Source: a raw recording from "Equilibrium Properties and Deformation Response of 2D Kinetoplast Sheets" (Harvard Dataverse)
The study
The authors purify kinetoplasts, the mitochondrial genome of the trypanosomatid Crithidia fasciculata, each a sheet of thousands of interlocked DNA rings, and film them one at a time in microchannels, either at equilibrium or while an electric field drives one into a narrow constriction.

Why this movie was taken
It is one of ten equilibrium recordings, collected to measure the sheets undisturbed. The sample is cell-free: no cell or vesicle is present. Grey is fluorescence of the DNA dye YOYO-1 (63x/1.4 oil objective; 0.5x TBE with beta-mercaptoethanol and polyvinylpyrrolidone). The PDMS channel is 2 µm deep and holds the sheet face-on to the camera; its walls are not visible. The loading voltage was off and no stimulus is recorded. The whole recording is shown: 500 frames, 0.08 s apart, 0 to 39.92 s, each the mean of 4 raw frames (50 frames/s, the depositors' rate; no timestamps in the file), so faster motion is blurred. Field 21.6 x 19.7 µm, 0.0577 µm per pixel after 3x enlargement (raw 0.173). Light smoothing, fixed contrast, no registration or bleach correction. Temperature unknown.

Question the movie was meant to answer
How do the position, orientation, outline and brightness pattern of a single kinetoplast behave over time without an applied field?

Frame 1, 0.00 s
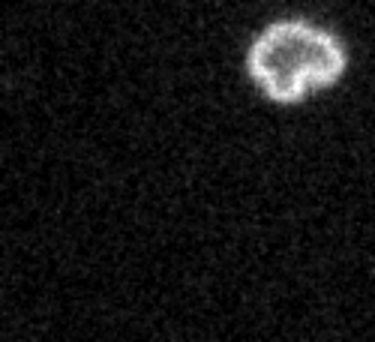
The object is a single kinetoplast, the mitochondrial genome of *Crithidia fasciculata*, freed from its cell. From other work, it consists of about 5,000 minicircles of roughly 2.5 kb, which mostly encode guide RNAs for RNA editing, and a few dozen maxicircles carrying rRNA and respiratory genes. The rings are topologically linked, each minicircle to about three neighbours, so the genome holds together as one molecular sheet without protein. In the cell, proteins pack it into a disc about 1 µm across; once purified, it swells and tends to curve into a cup.

With no field and no metabolism, only thermal motion, the sheet's own elasticity and confinement should act here. The recording tests whether the sheet merely drifts and turns, or also changes shape.

The sheet now lies open, about 5.6 by 4.8 µm, with a continuous bright YOYO-1 rim around a dimmer but still stained interior. The rim probably reflects denser, more heavily linked DNA at the edge, with upturned margins seen edge-on perhaps adding to it. A deep notch bends the rim inward beside a rounded lobe, making the outline kidney-shaped. One frame cannot tell whether this is a built-in feature or a passing fluctuation; if built in, it should persist and rotate with the sheet.

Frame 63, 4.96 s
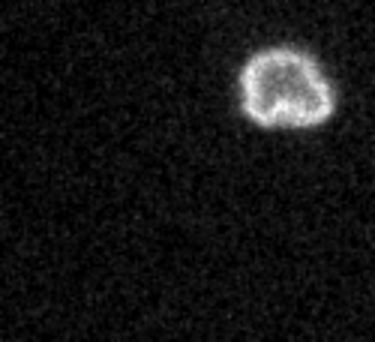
The kinetoplast is being carried, turned and flexed at once. It moves about 1.8 µm at a fairly steady 0.4 µm/s in one direction, whereas its step-to-step scatter implies only about 0.4 µm of thermal spread in 5 s. Weak residual flow or stage drift is therefore probably carrying it, with diffusion superimposed. It turns about 37° clockwise by 4.2 s, the lobe, indentation and opposite corner going round together, then swings back by about 8° by 4.96 s; such a reversal suits thermal rotation better than steady turning.

The sheet also squares up. The flank beside the opposite corner straightens by about 3.4 s, and the inward ridge retreats toward the edge, staying about 0.15 µm shallower from 3.0 to 4.6 s. The outer notch becomes steadily shallower, leaving an almost flat edge at 4.96 s, yet a bright YOYO-1 ridge still bulges into the interior and is rising again. The margin is probably buckled or folded at this site. Because the feature persists and turns with the sheet, a built-in bend of variable depth now looks more likely than a passing ripple. The rim stays unbroken, so the linked network deforms without visibly tearing.

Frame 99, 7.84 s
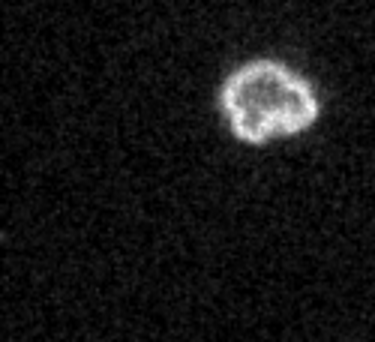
The kinetoplast recovers its lobed outline as its rotation continues to reverse. The lobe, inward ridge and opposite corner swing back together by about 17° counterclockwise, consistent with thermal rotation. Its centre moves about 1.2 µm in 2.9 s, again one way and several times farther than its thermal scatter would take it, so the slow carrying motion persists beneath the diffusion.

The buckled margin stays in register with the lobe as the sheet turns, which further supports a built-in bend. Its ridge bulges deeply inward near 5.4 s, eases back by about 6.6 s and deepens again by 7.0 s. The outer mouth beside the lobe, almost flat at the start, has reopened by 5.8-6.2 s.

A second inward bend on the lobe's other flank is deepest near 6.2 s, making the lobe stand out as a pocket. The upper flank next to the opposite corner also bends inward again as the squared outline relaxes. Later dents seen in single frames, including 7.84 s, do not last into the following frames. Linked rings can probably pivot and slide locally, letting the margin flex while the bright YOYO-1 outline stays unbroken.

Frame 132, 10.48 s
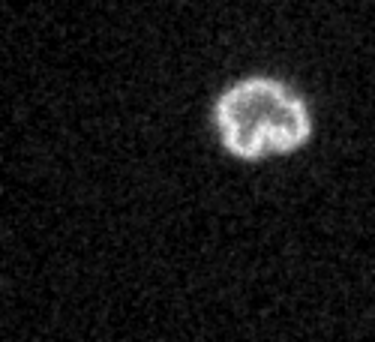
The kinetoplast relaxes its main buckle briefly and then folds it again, while keeping nearly the same orientation. The inward ridge beside the lobe stays deep until about 9.2 s, retreats roughly 0.25 µm toward the edge by 9.9 s, and returns to its earlier depth by about 10.5 s. The retreat and return each take about half a second, as a thermally bent margin pulled back by its own elasticity against solvent drag might do. The ridge never disappears, strengthening the case for a lasting buckle of fluctuating depth.

The bends on the upper flank and on the lobe's outer flank are both present throughout. Their depth seems to change from frame to frame, but this flicker barely exceeds image noise once neighbouring frames are compared, so it cannot be read as separate folding and recoil. They look like standing features of the margin.

The sheet moves about 1 µm, mostly after 8.7 s, and turns only a few degrees apart from a clockwise swing of about 7° in the last 0.7 s. Its overall span barely changes, pointing to bending rather than swelling or stretching of the linked DNA.

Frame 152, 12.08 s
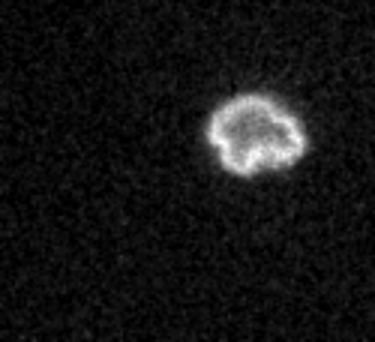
The kinetoplast holds its main buckle deep while it is carried along. The inward ridge beside the lobe stays bent well into the interior throughout, with only small changes in depth, so the folded margin can persist for over a second without relaxing. This differs from the brief retreat just before 10.48 s and suggests that the fold fluctuates around a preferred inward position.

The upper flank is flattest near 11.0 s and is bent inward again by 11.4 s, though this change is only slightly larger than the image noise. The lobe's outer flank stays indented throughout. These shallow bends therefore look like standing parts of the sheet's shape, and no reliable bending time can be read from them.

The centre moves roughly 1 µm in 1.6 s in one direction, about three times what its thermal scatter would give, so residual flow or stage drift is probably responsible. The lobe and opposite corner turn by only a few degrees. The YOYO-1 rim stays continuous and the long span changes by only a few percent, so the linked rings are probably accommodating bending rather than large-scale stretching.

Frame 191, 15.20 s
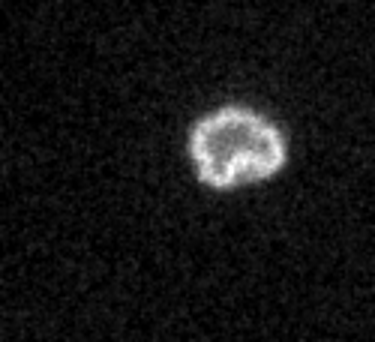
The kinetoplast relaxes its main buckle for about two seconds, then folds it inward again. The ridge beside the lobe retreats by roughly 0.2 µm between 12.1 and 13.0 s, stays shallow until about 14.6 s, and is deep again by 15.1 s. The linked network therefore holds intermediate depths for seconds as well as snapping between them within half a second. Because the ridge never flattens out, a lasting buckle whose depth fluctuates thermally remains the best reading.

The neighbouring bends on the lobe's outer flank and on the upper flank remain shallow and present throughout. Single frames make them look sharper or straighter, but these appearances do not last into adjacent frames, so elastic recoil of the flanks cannot be claimed here.

The sheet hardly moves for the first half second, then travels on in the same general direction, about 1.3 µm in all. It turns only a few degrees. Diffusion superimposed on a slow steady drift would give this uneven pace. Its span stays within a few percent and the YOYO-1 rim stays continuous, again favouring bending over stretching.

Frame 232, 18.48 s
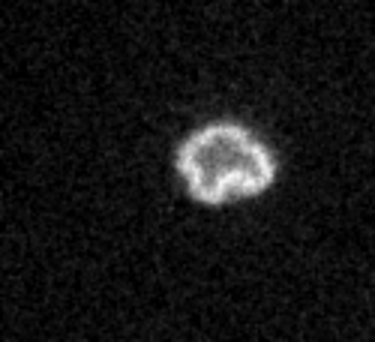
The kinetoplast keeps its main buckle folded deeply inward for most of this interval, its longest deep phase so far. The ridge beside the lobe stays close to its innermost position from 15.2 to about 18.3 s, easing only slightly near 15.8 s. Together with the shallow phase before it, this shows the fold dwelling for a few seconds at different depths, as a soft bend in the linked network driven by thermal kicks could do.

The upper flank is bent inward more at 16.6-17.0 s than at 17.4-17.8 s, and the lobe's outer flank is somewhat deeper from 16.6 to 17.4 s. Both changes are only a little above the image noise and overlap in time, so they do not show that the two sites bend in turn. Neither bend disappears.

The sheet moves about 1.1 µm in uneven steps, slowest between 15.76 and 17.36 s, as diffusion superimposed on a slow drift would allow. It swings about 8° clockwise by 17.4 s and back by 18.5 s. Neither its span nor its YOYO-1 rim shows lasting stretching or rupture.

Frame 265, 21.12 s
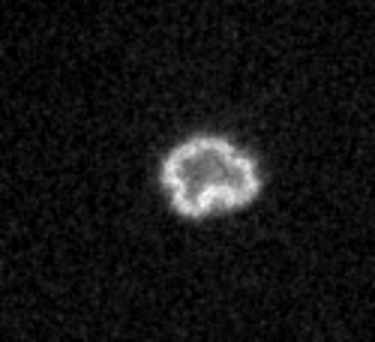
The kinetoplast lets its main buckle relax, then folds it inward again. The ridge beside the lobe retreats by about 0.2 µm between 18.3 and 19.0 s and stays mostly shallow until about 20.2 s. The outer mouth shallows with it, nearly filling at 19.4 s and again near 20.2 s, as though the folded margin were unrolling toward the edge. By 20.6-21.1 s the ridge is deep again and the mouth has reopened. The return to the same site again fits a lasting buckle of fluctuating depth.

The bends on the lobe's outer flank and on the upper flank stay shallow and visible throughout, with changes no larger than image noise. They give no sign of dents that vanish and reform together, so coupling between the sites cannot be judged from them.

The sheet moves about 1.2 µm in the usual direction, several times its thermal spread for this time, and turns by no more than about 6°. Its length and width vary by only 1-2%, and its YOYO-1 rim stays unbroken, so the linked rings are probably accommodating the change by bending.

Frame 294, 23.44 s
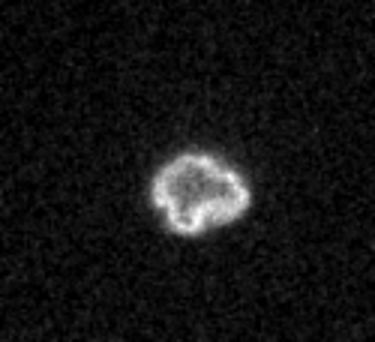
The kinetoplast relaxes and refolds its main buckle, then turns. The ridge beside the lobe eases outward from 21.1 s, is shallowest near 22.1 s, and moves about 0.2 µm back inward by 22.6 s, again without disappearing. This repeated excursion of one stretch of margin, taking about half a second each way at its fastest, supports an elastic sheet fluctuating about a lasting folded form.

Between about 22.3 and 23.0 s the whole sheet swings roughly 10° counterclockwise, with the lobe, opposite corner and far side moving together. Such a turn, opposite in sense to the first one, fits thermal rotation better than steady spinning.

The lobe's outer flank is nearly straight at 23.0 s and indents by 23.4 s, so the lobe briefly rounds into a pocket around a dim interior. The neighbouring cleft keeps about the same depth, giving no evidence that a margin slides across it.

The sheet moves about 1.1 µm, mostly after 21.52 s and largely one way, so residual flow or stage drift remains likely. Its span and continuous YOYO-1 rim again favour bending over stretching.

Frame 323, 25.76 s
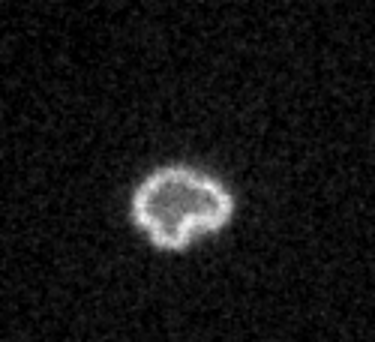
The kinetoplast lengthens slightly and then begins to turn, while its main buckle stays at an intermediate depth. Its long span grows by 2-3% between 23.4 and 25.0 s and remains near that length. So small a change could come from slight unbending or tilting as easily as from stretching of the linked DNA.

The ridge beside the lobe hardly changes position. The outer notch becomes shallowest for about 0.4 s near 25.0 s and deepens again by 25.4-25.8 s, so the lobe ends more clearly set off. The edge therefore shallows briefly rather than staying closed for over a second, and an overlapping margin is not needed to explain it, although out-of-plane tilt could contribute.

The lobe's outer dent has softened by 23.8 s. The upper flank shows no change beyond image noise.

From about 25.0 s the sheet turns roughly 10° counterclockwise, its lobe, corner and far side moving together. It moves about 1.3 µm, over half of it in the last 0.8 s, again in the same general direction and well beyond its thermal spread.

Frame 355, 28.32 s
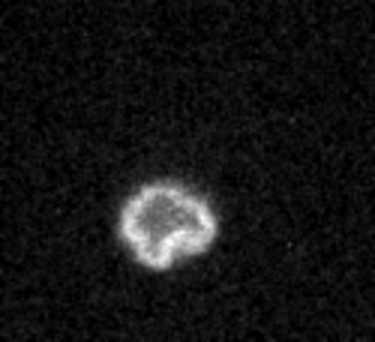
The kinetoplast deepens its main buckle and continues its counterclockwise turn before swinging back. The inward ridge beside the lobe moves about 0.15 µm farther in between 25.8 and 27.4 s, while the notch outside it grows deeper, most clearly at 26.6-27.8 s. The cleft is therefore at its most open here, rather than covered by an overlapping margin. Inward movement on both faces suggests that the whole margin bends at this site, with the linked rings pivoting to follow.

The upper flank bends inward slightly more near 27.0 s, opposite the ridge, so the sheet has a modest waist. Its changes from one frame to the next are too close to image noise to time a notch and its recoil. As the ridge deepens, the long span shortens by about 2%, as folding would produce.

The lobe, opposite corner and far side turn together, reaching about 7° counterclockwise of the starting orientation by 27.2 s, then swinging back roughly 10° by 28.32 s. The sheet moves about 1.3 µm, mostly after 26.64 s and in the same general direction as before.

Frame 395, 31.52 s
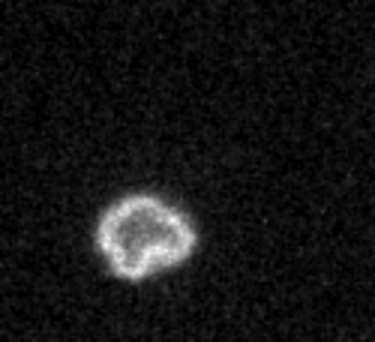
The kinetoplast folds its main buckle more deeply than before, then releases it. The ridge beside the lobe moves inward from 29.0 s, reaches its innermost position at about 29.7-29.9 s, and retreats by roughly 0.3 µm by 30.6 s. The bright YOYO-1 band there broadens at the deepest point, so the margin may be tilted or overlapped within the fold. The release takes under a second, as elastic recoil against solvent drag could.

The opposite corner swings about 5° toward the upper flank by 29.4-30.2 s and then returns, while the lobe barely turns, so the two parts of the sheet splay slightly around the fold as it deepens. The upper flank is almost straight near 30.2 s, when the ridge is retreating. The buckle probably acts as a soft hinge, with the upper flank adjusting to it, although one cycle cannot establish this.

The lobe's outer flank is most indented at 28.6 s. The sheet moves about 1.5 µm, fairly steadily and one way, well beyond its thermal spread, so residual flow or stage drift remains likely. Its overall span changes little.

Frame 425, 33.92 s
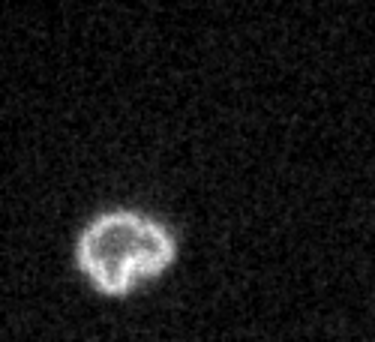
The kinetoplast folds its main buckle progressively inward and makes a quick turn. The ridge beside the lobe is shallow at 31.5 s, deepens over about two seconds and ends as a steep inward peak, roughly 0.25 µm farther in by 33.8 s. This slow build-up contrasts with the sub-second release near 30 s, but thermal bending of one soft buckle could produce both.

The upper flank is nearly straight at about 31.8 s and most indented near 32.6 s, and the lobe's outer flank indents distinctly at 33.0 s for about 0.4 s. The bends therefore do not reach their deepest together, which argues against one tightly coupled folding motion, although weak coupling remains possible.

The sheet rotates a few degrees clockwise until 33.0 s, then about 15° counterclockwise in under a second, with lobe, opposite corner and far side moving together. Its orientation is thus wandering rather than held. It moves about 1.4 µm, again fairly steadily and one way, keeping residual flow or stage drift likely. The span hardly changes, so bending still explains the shape changes better than stretching.

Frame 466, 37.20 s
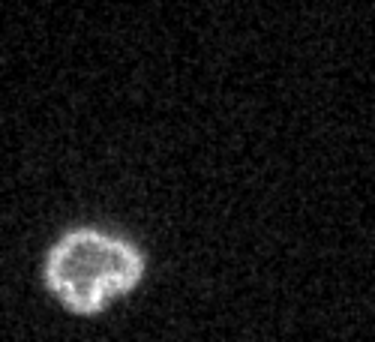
The kinetoplast holds its main buckle deep, then relaxes it, while being carried faster than at most earlier times. The ridge beside the lobe stays far into the interior until about 35.0 s, then eases outward by 0.1-0.15 µm by 35.5-36.0 s and remains at that intermediate depth. It again relaxes without flattening, as expected for a lasting buckle of variable depth.

The upper flank and the lobe's outer flank are both bent inward at about 34.6 s. Both are shallower by 35.0 s, a coincidence that could be chance or weak coupling through the linked rings. As the main ridge relaxes, the long span increases by about 2%, consistent with partial unbending.

At 37.20 s a bright YOYO-1 hook appears on the lobe's outer flank in one frame, but it is not sustained in the frames just before it, so it cannot be taken as a tighter fold.

The sheet travels about 2.1 µm at 0.63 µm/s, mostly one way and far beyond its thermal spread of about 0.4 µm. This makes residual flow or stage drift the likely cause. It turns by only several degrees either way.

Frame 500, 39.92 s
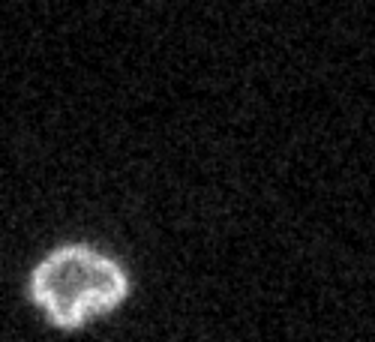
The kinetoplast ends the recording still flexing around the fold it began with. At 38.6-39.1 s it becomes about 5% longer and 3% narrower for less than half a second, then recovers. The upper flank, most indented near 37.8 s, is nearly straight at 39.0 s, so unbending of the waist probably contributes to the brief lengthening, although some reversible stretch of the linked network or tilt is possible.

The bright YOYO-1 hook on the lobe's outer flank does not persist. This flank keeps its shallow bend and ends somewhat more indented. The inner ridge is deepest near 37.8 s, eases outward from 38.2 to 39.0 s, then deepens slightly again by the end. Having lasted about 40 s, it is best explained as a built-in buckle, though a fold relaxing over minutes would look the same.

The sheet moves another 1.3 µm, mostly one way, and turns about 6° clockwise near the end. Its displacement still exceeds the thermal spread of about 0.3 µm several times over, so it is not purely diffusive.

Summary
The kinetoplast is a sheet of topologically linked DNA rings, moved here by thermal forces and a slow one-way drift, with shape restored by its own elasticity. It kept a bright YOYO-1 rim, a dimmer interior, a lobe and an inward ridge from 0 to 39.92 s. It turned about 37° clockwise by 4.2 s, swung most of the way back by 7.84 s, then wandered through about 30° with several reversals.

Three inward bends were built into its margin almost throughout: the main buckle and shallower bends on the lobe's outer flank and upper flank. The main buckle moved most. Its ridge retreated and returned by 0.2-0.3 µm without flattening (shallow at 3.0-4.6, 9.9, 13.0-14.6, 19-20 and 30.6-32 s; deep at 15-18.3, 29.8 and 33.8-35.0 s), sometimes within half a second, sometimes holding for seconds. Most flank flicker was too small to separate from noise, apart from a straighter upper flank at about 3-5 s and brief dents such as that at 33.0 s. Span stayed within about 5% of its mean, its largest excursion at 38.9 s, and the rim never visibly tore, so bending probably dominated over stretching. Meanwhile, the sheet travelled about 18 µm net, nearly straight.

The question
The movie answers it partly. Outline and brightness pattern are clear: the sheet fluctuates around a lasting folded shape, and the bright rim persists, as 0.00, 12.08, 21.12, 31.52 and 39.92 s show. Orientation spans about 45° and reverses repeatedly, but 40 s of one sheet gives only a rough measure of rotational diffusion.

Position is not explained by undisturbed diffusion. The sheet drifts at about 0.45 µm/s, while its scatter around that drift (roughly 0.011 µm²/s) would carry it only about 1.3 µm in 40 s. Among three sibling recordings, one drifts similarly, at about 0.36 µm/s, and two at under 0.1 µm/s, so drift is not an inherent property of the sheets; residual flow, field or stage drift is likely. One focal plane cannot separate tilting from sliding, and one sheet cannot show what is typical.

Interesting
First, the bends keep fixed sites while the main ridge rises and falls. Linkage may vary locally, making some margin pre-curved. In other work, maxicircles are enriched at the periphery, and simulations show that linked maxicircles there can buckle the sheet like an elastic band (PMC12604670). I am confident of the persistence, only moderately of the cause. Longer recordings, and reimaging after deforming the sheet, would show whether the same sites return; maxicircle cutting or light topoisomerase II treatment would test the role of rings and links.

Second, the main ridge loses memory of its depth over roughly a second, yet sometimes dwells at one depth for several. This may be ordinary thermal bending of a soft buckle, or friction in a fold or contact with the channel may hold it. Confidence is low. Three-dimensional imaging and varied salt, dye or channel depth would test it.

Third, the inner ridge and upper bend form a waist. This could be a simple fold or, speculatively, a network isolated while replicating or dividing. Confidence is very low. Comparing total DNA fluorescence with unit-size kinetoplasts, or purifying from synchronized cells, would distinguish these.

